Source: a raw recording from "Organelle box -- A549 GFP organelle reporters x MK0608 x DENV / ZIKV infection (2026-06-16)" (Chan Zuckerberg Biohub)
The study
Live A549 human lung adenocarcinoma cells carrying one GFP organelle marker and one mCherry virus reporter are filmed with or without dengue or Zika virus, and with MK-0608 (an inhibitor of viral genome replication) or its solvent DMSO. For this marker the arms are uninfected or Zika-infected, each with DMSO or 30 µM MK-0608.

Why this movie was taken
It is one of 9 fields from well A4, the uninfected, DMSO-treated control; fields may overlap. Top left: GFP-SEC61B (endoplasmic reticulum). Top right: label-free phase, one plane. Bottom left: mCherry pAL17, a ZIKV translocation sensor; from general knowledge, such sensors are anchored in the endoplasmic reticulum and move into the nucleus once cut by the viral protease. Bottom right: merge, GFP green, mCherry magenta. Spinning-disk confocal, 0.353 µm per pixel. Only 4 frames, at 0, 6, 12 and 18 h after the first, so cells can move, divide or detach unseen. GFP is a maximum projection that may not span the cells' whole depth. Fluorescence is shown with gamma 0.7 and fixed contrast, and may saturate; bleaching, drift and focus are uncorrected.

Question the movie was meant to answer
Without virus or antiviral, how do the SEC61B signal, the sensor's distribution and the cells look over 18 h, and does anything change?

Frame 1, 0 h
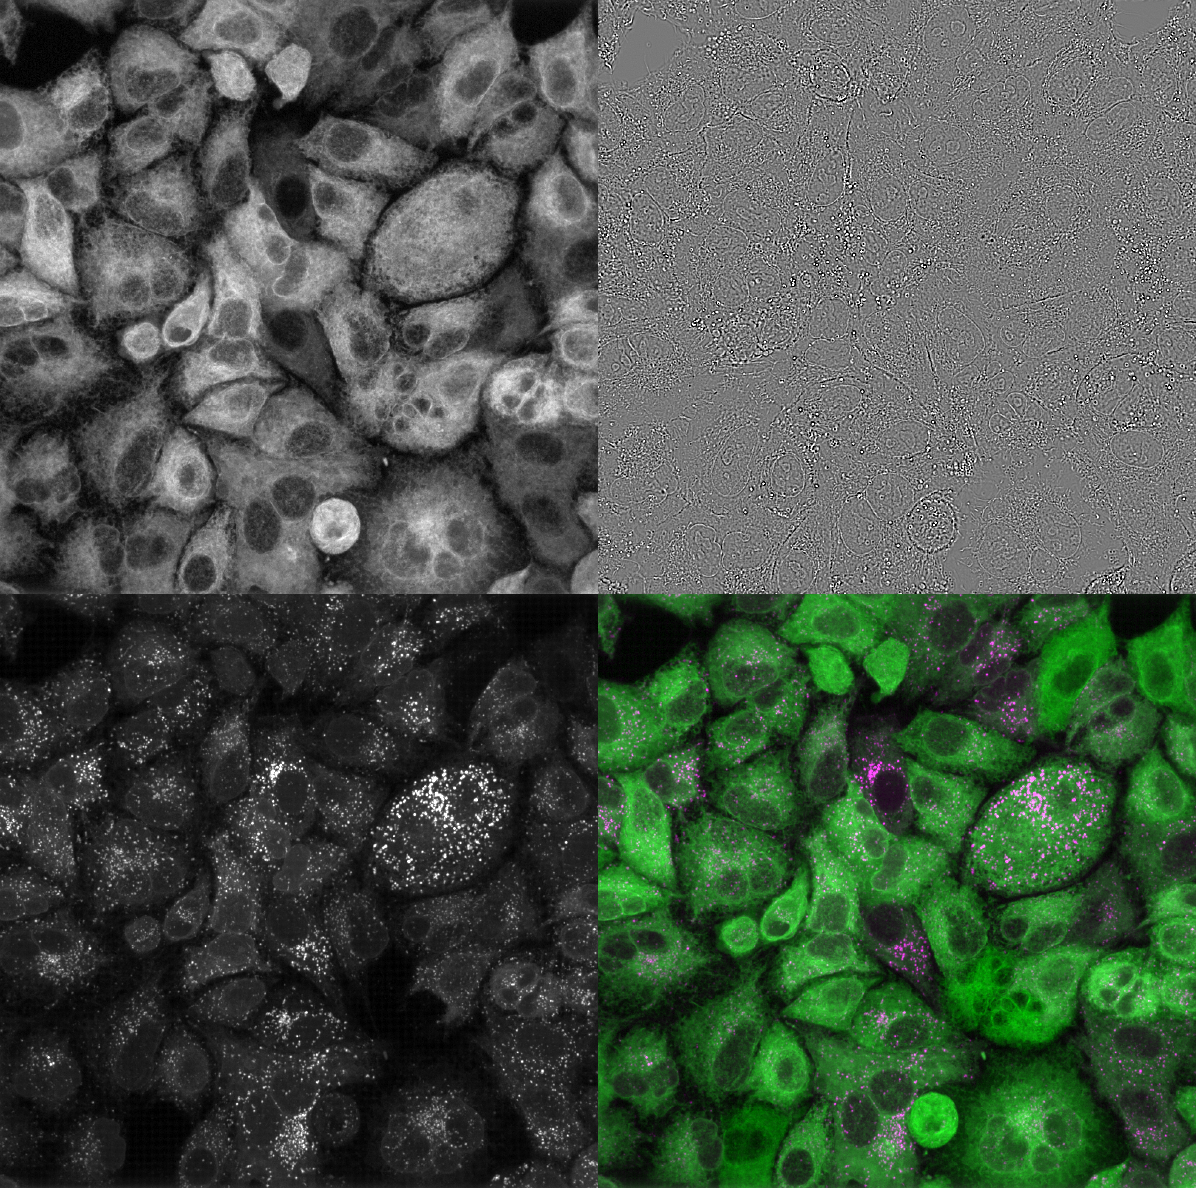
These A549 cells, from an alveolar-type lung carcinoma, form a nearly confluent sheet with a few gaps. SEC61B is a subunit of the ER translocon, the channel through which new proteins enter or insert into the ER; its GFP tag therefore marks the membrane that flaviviruses remodel to replicate. The sensor should stay tethered to the ER unless viral protease frees its mCherry to enter the nucleus. This uninfected, DMSO-treated well tests how stable both readouts are when there is neither virus nor drug.

At the start, the ER looks intact: SEC61B fills the cytoplasm, rims the nuclei and thins into a lacy network at spread cell edges. The sensor shows no clear nuclear accumulation, as expected without protease. Its mCherry is faint and diffuse, with bright puncta often clustered beside nuclei. These are probably lysosomes or late endosomes, where mCherry resists acid and degradation, though aggregates are possible.

The population is uneven. Some cells carry little SEC61B but many puncta, while one strongly SEC61B-positive cell with several dark, rounded compartments has almost no sensor, so the two constructs vary independently. Several cells have multiple or lobed nuclei, and a few compact, rounded cells could be dividing or detaching; one frame cannot decide.

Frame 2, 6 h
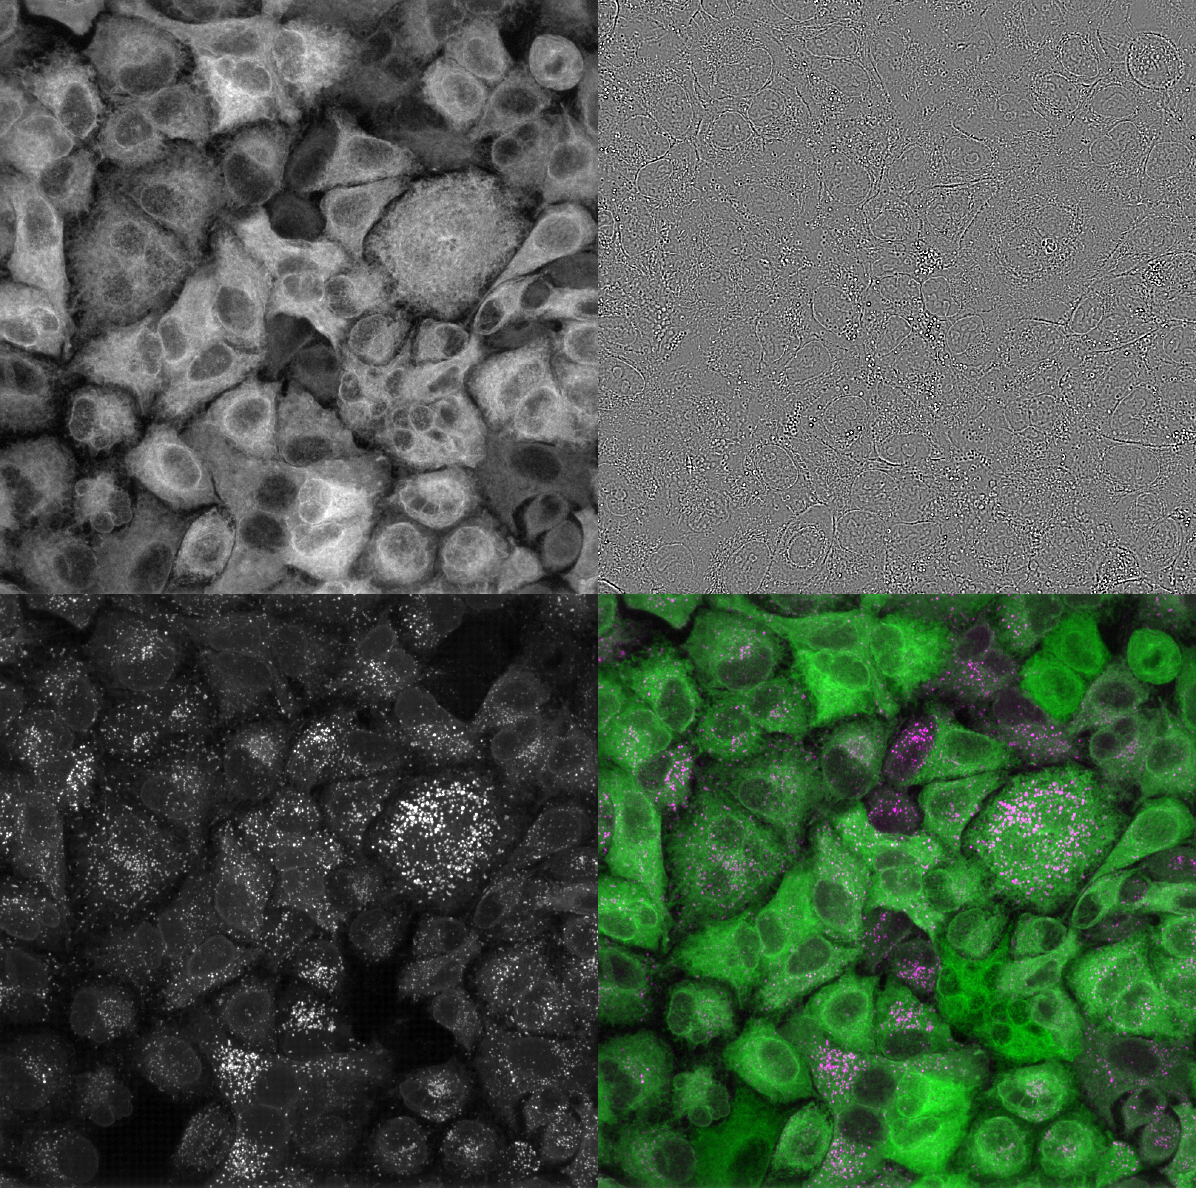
The sheet keeps growing and rearranging, with no sign of ER collapse or sensor activation; cell-free gaps shrink from about 7% to 3% of the field. Several cells have probably divided. The strongly SEC61B-positive, sensor-poor cell near the upper edge is replaced by two similar neighbours, and the two SEC61B-poor, puncta-rich cells in the centre each appear as a smaller pair. Daughters that share cytoplasm and transgenes would keep the parent's expression pattern, though migration could also bring similar cells together.

Where compact or rounded, SEC61B-bright cells stood, bright spread cells now lie, so mitotic rounding followed by respreading fits better than death. One newly rounded cell, its centre poor in ER as expected around a spindle, shows the process may be continuing. Near the lower edge, three compact cells occupy the place of one large multinucleate cell; a multipolar division could give such a trio, though migration could too.

SEC61B still forms a lacy network and still outlines the dark compartments of the sensor-poor cell like nuclear envelopes, so several nuclei or micronuclei remain likelier than vacuoles. The sensor faintly rims some nuclei, supporting ER tethering, and is weaker inside most nuclei than around them. The giant cell keeps its many large puncta, which therefore exist without infection.

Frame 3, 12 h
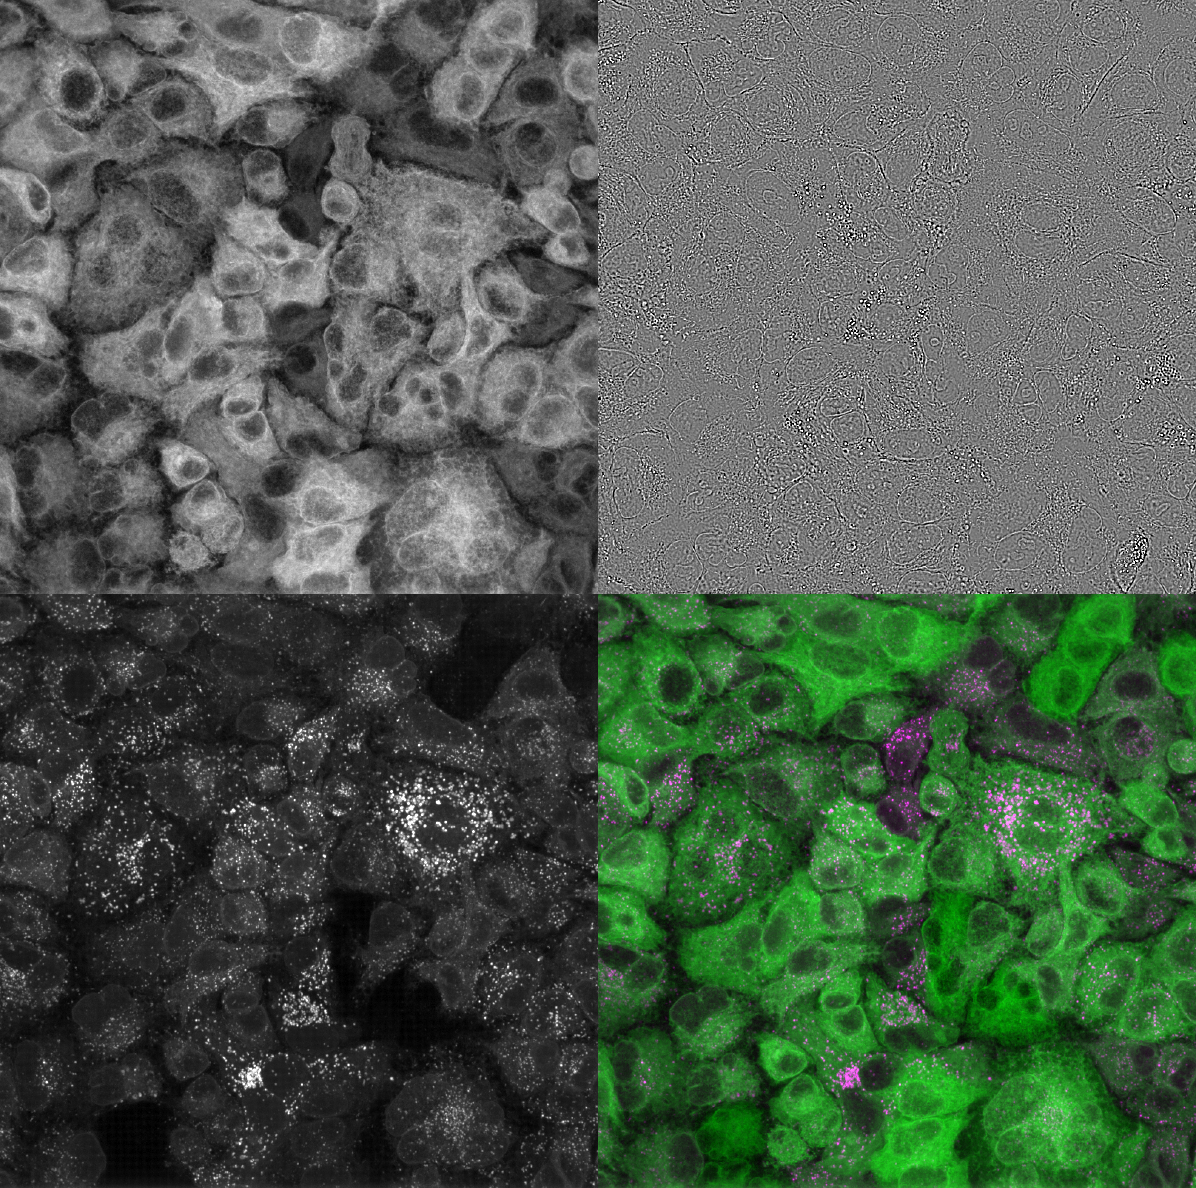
The uninfected sheet keeps remodelling and has almost closed its gaps, now under 1% of the field. The ER stays reticular, and the sensor remains weaker in most nuclei than in the cytoplasm, at roughly two-thirds, which still argues against protease-like cleavage. The giant cell has flattened from a smooth dome into an angular, spread cell. Two closely apposed nuclei, or one deeply folded nucleus, are now distinct and its puncta ring them, so the puncta probably lie in the cytoplasm and earlier overlay the nuclei in projection.

An hourglass-shaped, rounded cell beside the giant cell, with a waist in both SEC61B and phase, is probably in late mitosis.

Puncta remain dynamic without virus. They have become larger and brighter in another big cell, which has three nuclei, and a SEC61B-poor binucleate cell, whose puncta already lay in loose groups beside its nuclei, has packed many of them into one cluster about 8 µm across. If these are lysosomes, transport toward the microtubule-organizing centre and slow mCherry accumulation could explain both changes.

The sensor-poor, multicompartment cell now appears as two lobes or cells, each with dark compartments, so division, fission or simple separation are all possible. A large, multinucleate cell again occupies the place of the three compact cells near the lower edge; fusion, regression of an incomplete division or migration could explain it. A few small, compact cells could be newly divided, squeezed or dying, but there is no widespread loss.

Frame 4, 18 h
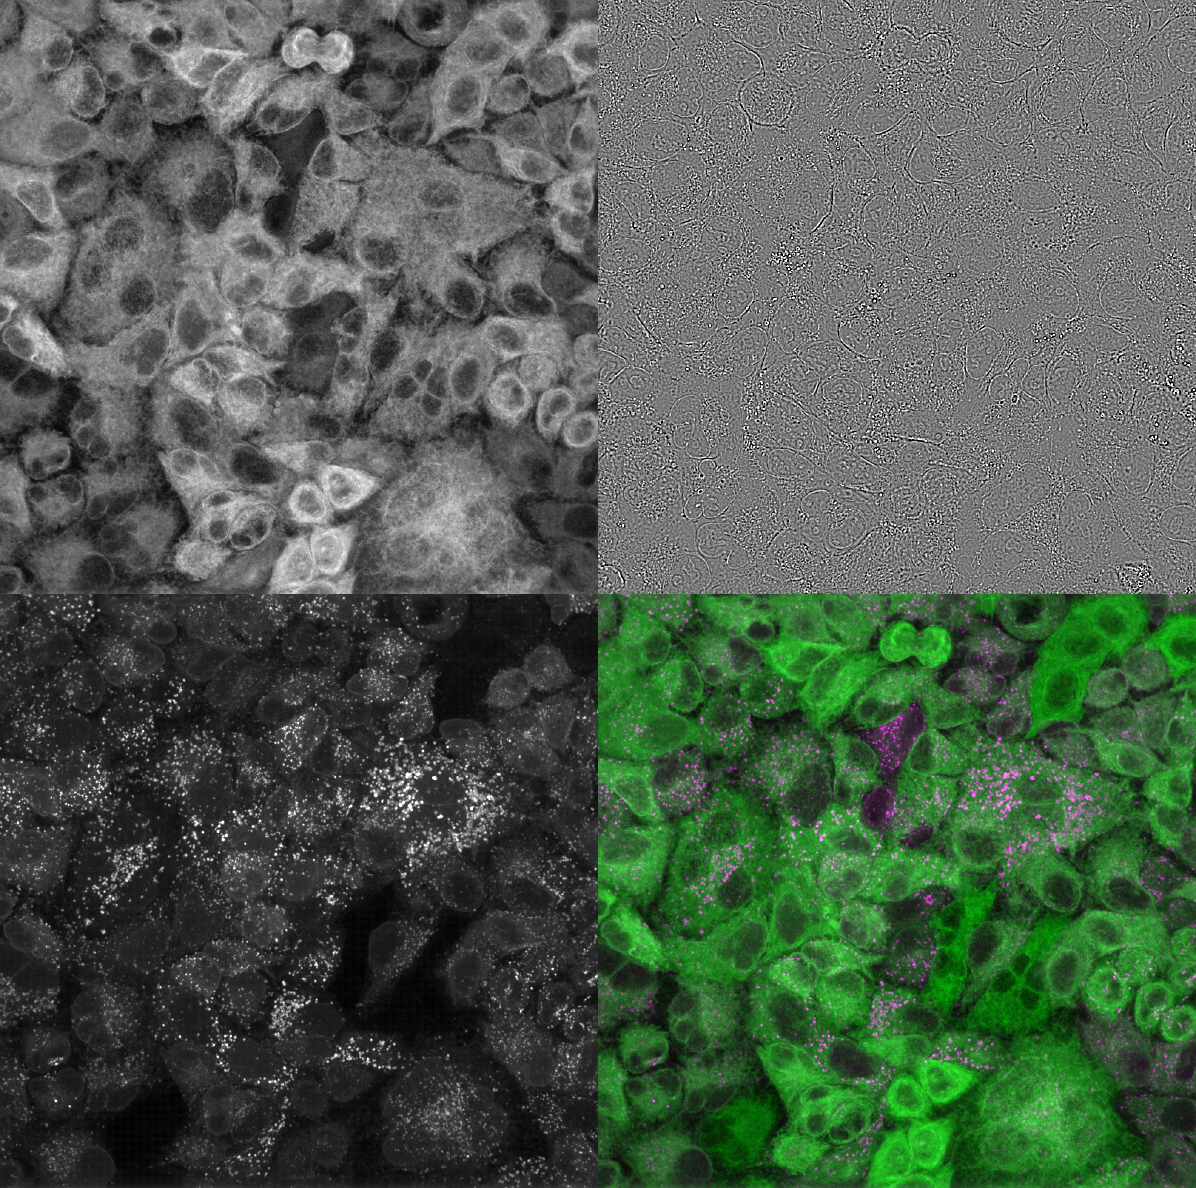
The uninfected sheet is still proliferating. Near the upper edge, a SEC61B-bright cell has rounded into two lobes joined by a narrow waist, the clearest evidence of cytokinesis so far, and a rounded cell at that edge has both SEC61B and sensor excluded from its centre, as expected when ER is kept out of the spindle region. Crowding by small cells also fits continued division: about four compact, SEC61B-bright cells lie where two spread ones lay. Three compact, ring-like cells near the right edge could be recent daughters, rounding cells or stressed cells.

The sensor-poor lobes are now distinct cells on either side of a sensor-positive neighbour. One keeps several tightly packed compartments separated by thin SEC61B-rich partitions, so it probably remains multinucleate or has a fragmented nucleus.

Puncta still reposition: the giant cell's now flank its nuclear region, while the tight juxtanuclear cluster is gone and puncta are strung out along the same place, so it has probably dispersed. Lysosome-like transport could explain this, so clustering alone would not indicate infection. In the big trinucleate cell the bright puncta have grown further.

SEC61B remains reticular, and the sensor still lacks strong nuclear accumulation. Over 18 h, cells and puncta rearrange without obvious ER collapse, sensor activation or widespread loss, although sparse sampling could miss individual deaths.

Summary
These uninfected A549 cells keep an intact ER while growing, dividing and rearranging. SEC61B, part of the channel that passes new proteins into or through the ER membrane, marks cytoplasmic ER and nuclear envelope. The sensor is expected to stay ER-tethered unless viral protease cuts it, freeing mCherry to enter the nucleus.

At 0 h the sheet is nearly confluent and varied: the two constructs differ independently between cells, and sensor puncta, probably lysosomes, often lie beside nuclei. By 6 h several cells appear as similar pairs, and bright spread cells occupy places where rounded cells stood, consistent with mitosis. At 12 h gaps have nearly closed (about 7% of the field at 0 h, under 1% now), an hourglass-shaped cell is probably dividing, a giant, puncta-rich cell has flattened, revealing two apposed nuclei or one folded nucleus, and another cell's loosely grouped puncta have packed into a tight cluster. By 18 h that cluster is gone, small cells crowd the sheet, and a two-lobed cell with a narrow waist is probably in cytokinesis. The ER remains reticular and most nuclei sensor-poor.

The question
The movie answers this clearly at the level of appearance, but only partly for amounts. At 0, 6, 12 and 18 h, SEC61B forms cytoplasmic networks and nuclear rims, with no obvious ER collapse. The sensor stays faintly cytoplasmic and punctate; in most nuclei it is roughly half to two-thirds of the nearby cytoplasm at every time, and slight haze over compact cells could come from thickness. A Zika-infected companion field shows what a response looks like: by 18 h many nuclei hold several times more sensor than their cytoplasm, and SEC61B gathers into bright juxtanuclear masses, neither of which happens here. What changes is cell shape, crowding, gap area and puncta position, with puncta enlarging steadily in one big trinucleate cell. Widespread loss is absent, but single deaths could be missed. Focus, flattening, crowding and possible bleaching prevent firm intensity comparisons. One control field cannot show DMSO's effect or behaviour in other wells.

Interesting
1. Near the lower edge, a large multinucleate cell at 0 h gives way to three compact cells at 6 h and another large multinucleate cell at 12 and 18 h. Multipolar division with failed separation or later fusion would explain this, and has been filmed in multinucleate lung cancer cells given asbestos fibres [PMC4891019]; migration is possible. Confidence is low to moderate. Filming every 10 minutes with membrane and histone markers would decide.

2. One rounded, SEC61B-bright, sensor-poor cell at 0 h is followed by two bright cells at 6 and 12 h and about four by 18 h. This may be one lineage through two divisions, with expression inherited. Confidence is low to moderate; 18 h is fast for A549, and immigration is possible. Dense tracking or single-cell barcoding would test it.

3. Large sensor puncta persist in the giant cell, and the area of bright puncta roughly triples in the trinucleate cell; neither visibly divides over 18 h, and mean puncta size across the field stays flat. Nondividing cells may accumulate mCherry in lysosomes, where it resists acid and proteases [PMC11864615], instead of sharing it between daughters. Persistence and growth are clear, the cause speculative. LAMP1 or LysoTracker labelling, a senescence assay and a lysosomal protease inhibitor would help.

